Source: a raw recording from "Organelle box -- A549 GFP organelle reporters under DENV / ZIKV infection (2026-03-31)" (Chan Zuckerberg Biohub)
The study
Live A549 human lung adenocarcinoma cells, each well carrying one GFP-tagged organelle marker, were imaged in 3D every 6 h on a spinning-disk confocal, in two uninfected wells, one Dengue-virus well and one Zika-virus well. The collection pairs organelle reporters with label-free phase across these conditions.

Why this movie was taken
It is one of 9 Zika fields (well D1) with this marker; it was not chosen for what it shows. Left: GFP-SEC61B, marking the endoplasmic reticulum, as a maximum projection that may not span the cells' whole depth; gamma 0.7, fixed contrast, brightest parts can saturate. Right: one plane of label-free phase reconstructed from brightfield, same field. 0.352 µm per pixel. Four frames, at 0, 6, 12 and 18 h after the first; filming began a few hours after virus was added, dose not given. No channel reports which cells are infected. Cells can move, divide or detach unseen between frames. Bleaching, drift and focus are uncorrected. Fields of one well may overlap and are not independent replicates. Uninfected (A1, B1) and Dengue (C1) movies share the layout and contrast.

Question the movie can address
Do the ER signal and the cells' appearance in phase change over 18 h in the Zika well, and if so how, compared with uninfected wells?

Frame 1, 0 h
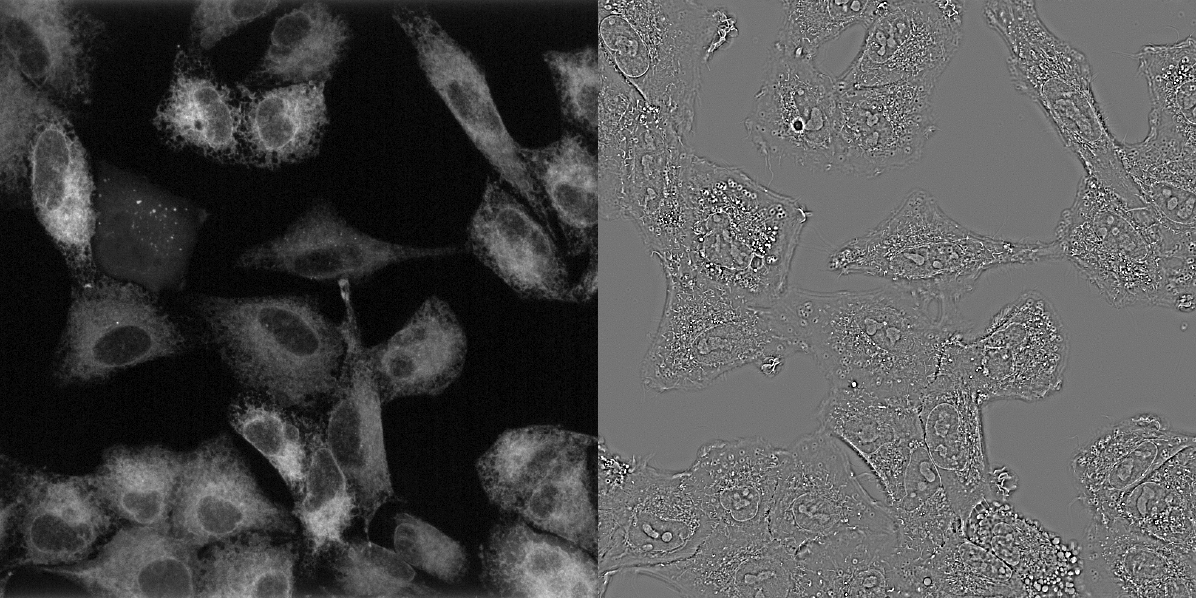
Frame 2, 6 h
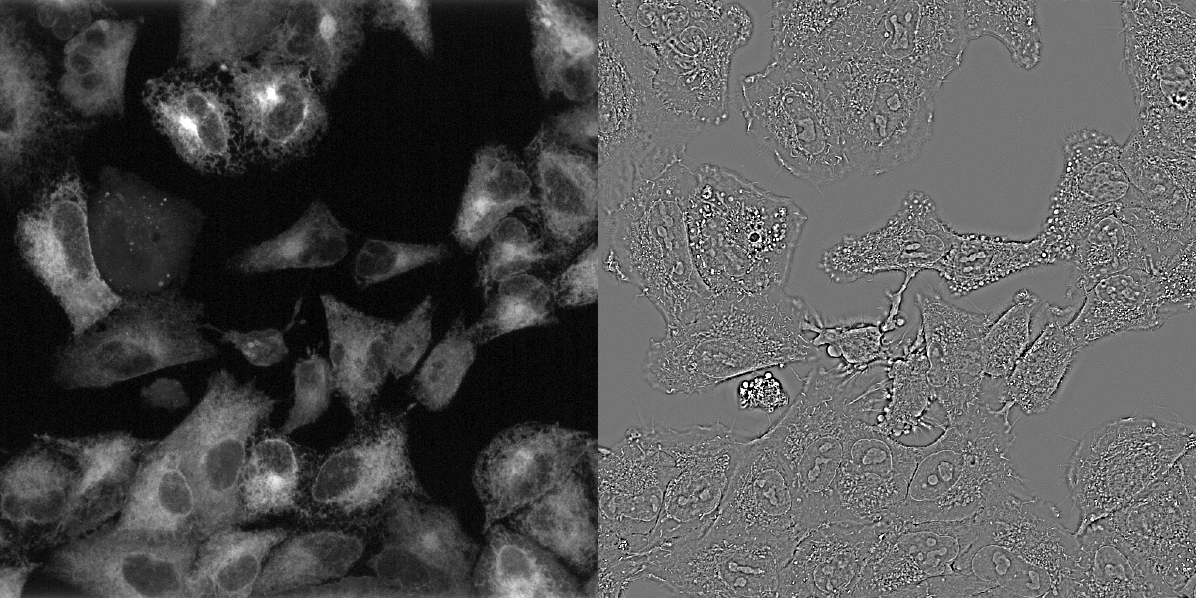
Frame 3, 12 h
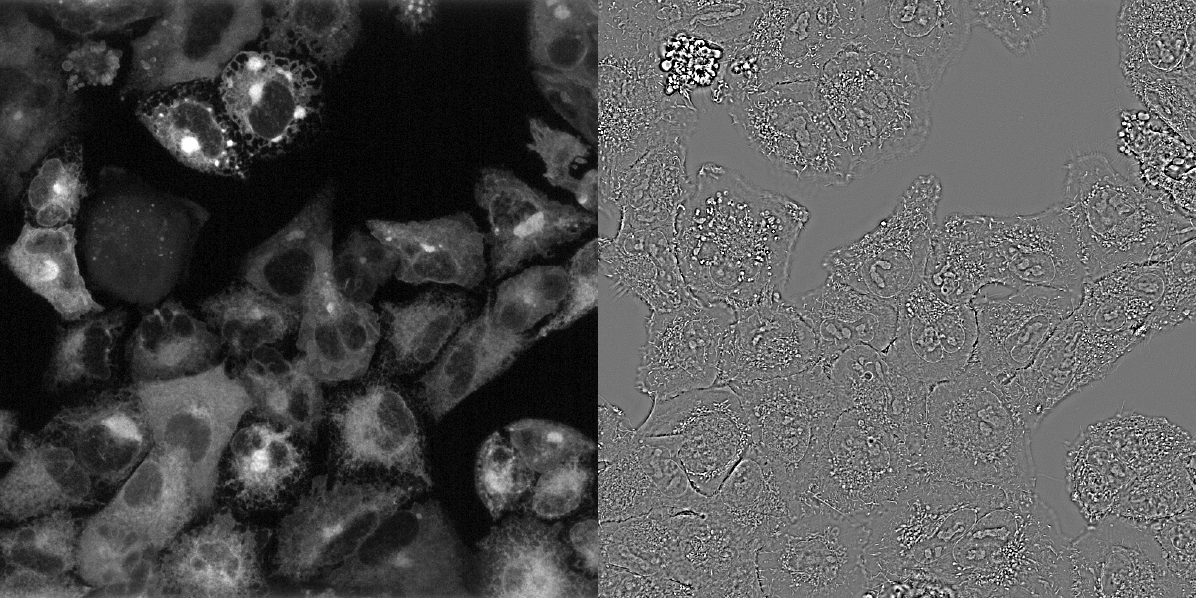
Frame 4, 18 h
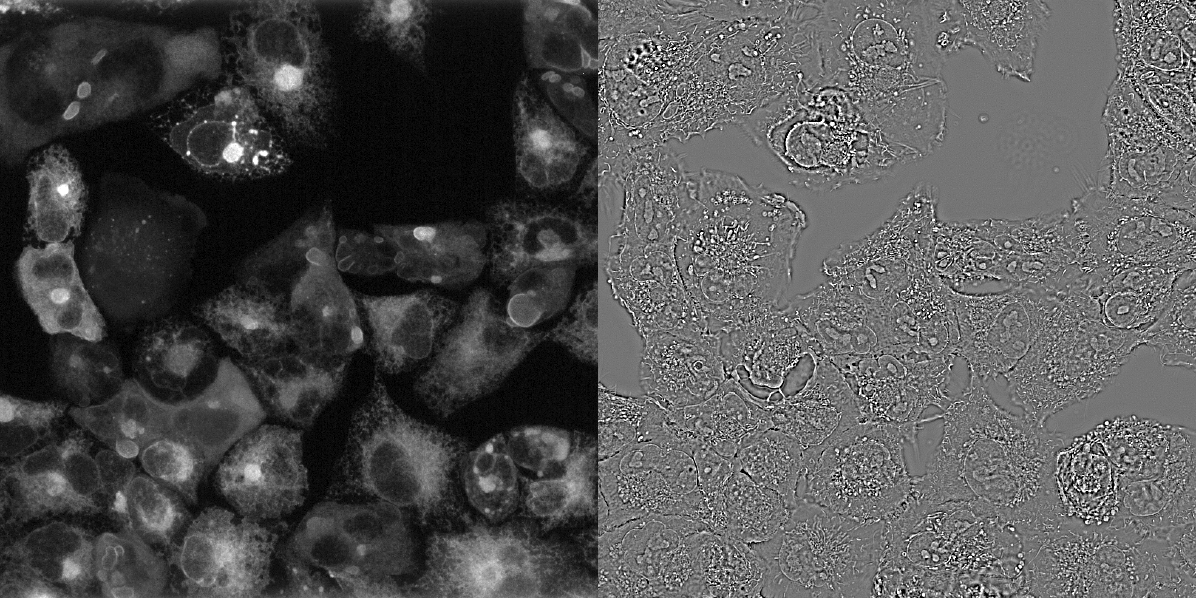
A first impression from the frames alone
Compact ER masses seem to mature from irregular, textured patches into single smooth, round bodies. Seen: in the bright lower-cluster cell, SEC61B is a diffuse one-sided focus at 6 h and a knobbly mass with coarse surrounding ER at 12 h. In what is probably the same cell at 18 h, it is one small, bright, round body within an evenly spread fine network. The lower of the two marginal cells shows a similar change from a broad patch at 12 h to a smaller, sharper oval at 18 h. Inference: ER first gathers and then condenses or coalesces, while the rest of the network may recover its even spread. That would fit stacked or cubic membrane rounding up, or a maturing replication compartment, better than simple ER crowding at the centrosome. Rounding suggests cohesion within the mass, but this is unproven. The mass may also have tilted or moved in the projection.

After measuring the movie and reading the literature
Zika-well ER clumps sharpen; rounding is patchy
In the Zika-virus well, clumps of endoplasmic reticulum beside the nucleus become sharper-edged with time, and two neighbouring cells show a ragged clump turning compact and round between 12 and 18 hours, but most clumps do not follow that path and the process resembles what is already published.

Zika virus rebuilds the endoplasmic reticulum (ER) into compartments for its replication. The first reader proposed that in this well the ER gathers beside the nucleus and then each ragged mass rounds into one smooth body.

What speaks against that as a rule comes first. Linking masses between 12 and 18 h by position in three Zika fields, circularity rose in 15 of 29, no better than chance, and only 10 of 29 became both smaller and rounder. Internal texture did not change. Of five masses tracked by hand, two became smaller and rounder, one shrank without robust rounding, and two grew.

The two that fit are the marginal cells. In the lower one, identifiable by outline, neighbours and nuclei, a cup-shaped mass becomes an oval: area 295 to 229 px, circularity 0.73 to 0.99. Its neighbour agrees, but half its mass is saturated at 18 h. The lower-cluster cell, the reader's main example, is only probably one cell, and its circularity runs 0.77, 0.83, 0.76 at half height, though its interior and the surrounding ER do become more even.

What holds more widely is that the bodies become sharply bounded. Edge sharpness rises from 6 to 18 h in all three Zika fields and in 21 of 29 links. Focus varied, but blurring to the earlier texture removes little of the gain. Two uninfected fields with the same reporter show diffuse one-sided ER and no round mass. The Dengue field gathers ER too, in larger, blunter masses; most of the difference goes once size is matched. All Zika fields are one well.

The best reading is a replication compartment becoming better defined (about 75%). That is inferred: no channel marks virus, and cohesion, coalescence and 3D shape are untested. The best-tracked mass dims as it shrinks, so no concentration at constant content is seen; bleaching or a tilting toroid in the maximum projection could produce its change. Setting this against ER crowding at the centrosome is a false choice, since published Zika compartments form around it.

No paper accompanies the data, but the process is in print. Zika-infected cells condense their ER from a loose 12 h stage to a compact toroidal or spherical body by 24 h; in A549, West Nile vesicle areas become more circular with time and Zika's are mostly circular at 24 h; live imaging shows Zika ER clusters growing and merging. What remains is a same-cell live view of compaction in two of five masses, one of them saturated. Frequent 3D imaging with a viral marker would settle it.

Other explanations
1. Aggresome-like clustering at the centrosome inside a vimentin/microtubule cage (PMC13288479), about 50% as contributing mechanism, compatible with the best explanation. For: A549, juxtanuclear, ER marker joins. Against or untested: no centrosome, vimentin or ubiquitin signal. The reader's choice of compartment over centrosomal ER is a false choice: published Zika compartments form around the centrosome.

2. Projection of a tilted or rotating cup or toroid: about 25% for the lower marginal cell's crescent-to-oval change. Cannot be excluded without the z-stack. Against as the whole story: edges sharpen across three fields.

3. Heterogeneity rather than maturation: round and irregular bodies coexist and each cell changes either way. About 50% for the rounding claim at 12-18 h; directly favoured by 15 of 29.

4. OSER, crystalloid ER or stress whorls: about 10-15%. For: bright ER bodies. Against: same reporter without virus gives none (two fields); infection-triggered whorls remain possible. Papers seen only in search.

5. Mistaken identity: about 35% lower-cluster cell, under 10% lower marginal cell 12-18 h.

6. Saturation, focus, bleaching: saturation makes the brightest masses look smooth; bleaching may explain dimming, not shape; focus is a small contributor to sharpness.

7. Late cell damage: about 10%. Against: masses appear at 6 h in spread cells.

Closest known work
PMC8699624 (opened at search words): nearest. In Zika-infected SNB19 cells the ER condenses from dispersed, through more compact at 12 h, into one compact body beside the nucleus by 24 h, toroidal (60% of infected cells) or spherical (19%); DENV-2 slower (48 h). Its Fig. 1 caption suggests early and mature forms are pictured. Differs: fixed cells at each time, other cell line, calnexin/KDEL.

PMC13288479 (opened): A549; WNV replication-vesicle area becomes more circular (Cir>0.6 in 16, 65, 80% at 16, 24, 40 hpi), about 80% of ZIKV cells at 24 hpi; ER marker in the cluster; authors write of ER 'compaction'. Differs: fixed, shape of vesicle area.

PMC10754076 (opened): live ER imaging in ZIKV-infected cells; clusters grow, merge, converge by the nucleus. Differs: reports growth and merging, not shrinking and rounding of one mass.

PMC7708840 (opened): crescent-shaped dense central ER with Sec61beta-GFP in ZIKV U87 cells at 48 h. Differs: one fixed time.

PMC13517270 (opened): NS3 alone makes a mostly spherical ER-recruiting body; circularity measured. Differs: transfection, end point.

Search results only, not opened: PMC9640912 (live ER in DENV), PMC5915449 (ZIKV factory development by EM), PMC8026990 (ER whorls).

LEFT AS NEW: only a live same-cell view of a mass becoming smaller and rounder, in 2 of 5 tracked masses, one of them saturated.

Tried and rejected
General per-mass rounding at 12-18 h: rejected, 15 of 29 links. Smoothing of the mass interior: rejected for the population, no change; only the lower-cluster mass smooths. Population rounding at 6-12 h: p=0.02 with all masses, p=0.15 for larger unsaturated ones, so suggestive only. Few 6-12 h links could be made in Zika fields: circularity up in 10 of 14 (5/6, 5/6, 0/2). Densification: rejected for the lower marginal mass, which dims. Focus as the sole cause of sharpening: blur test says a small part. Size as a confound of Zika v Dengue: removes most of it. Outlining masses in phase: no consistent body seen. An eye-picked pair of rounding tracks in ZIKV_0 is not used as evidence. The first draft said there was no focus change; the texture values did not support that and it is corrected. ZIKV_5 and the remaining movies were not opened (limit of five).

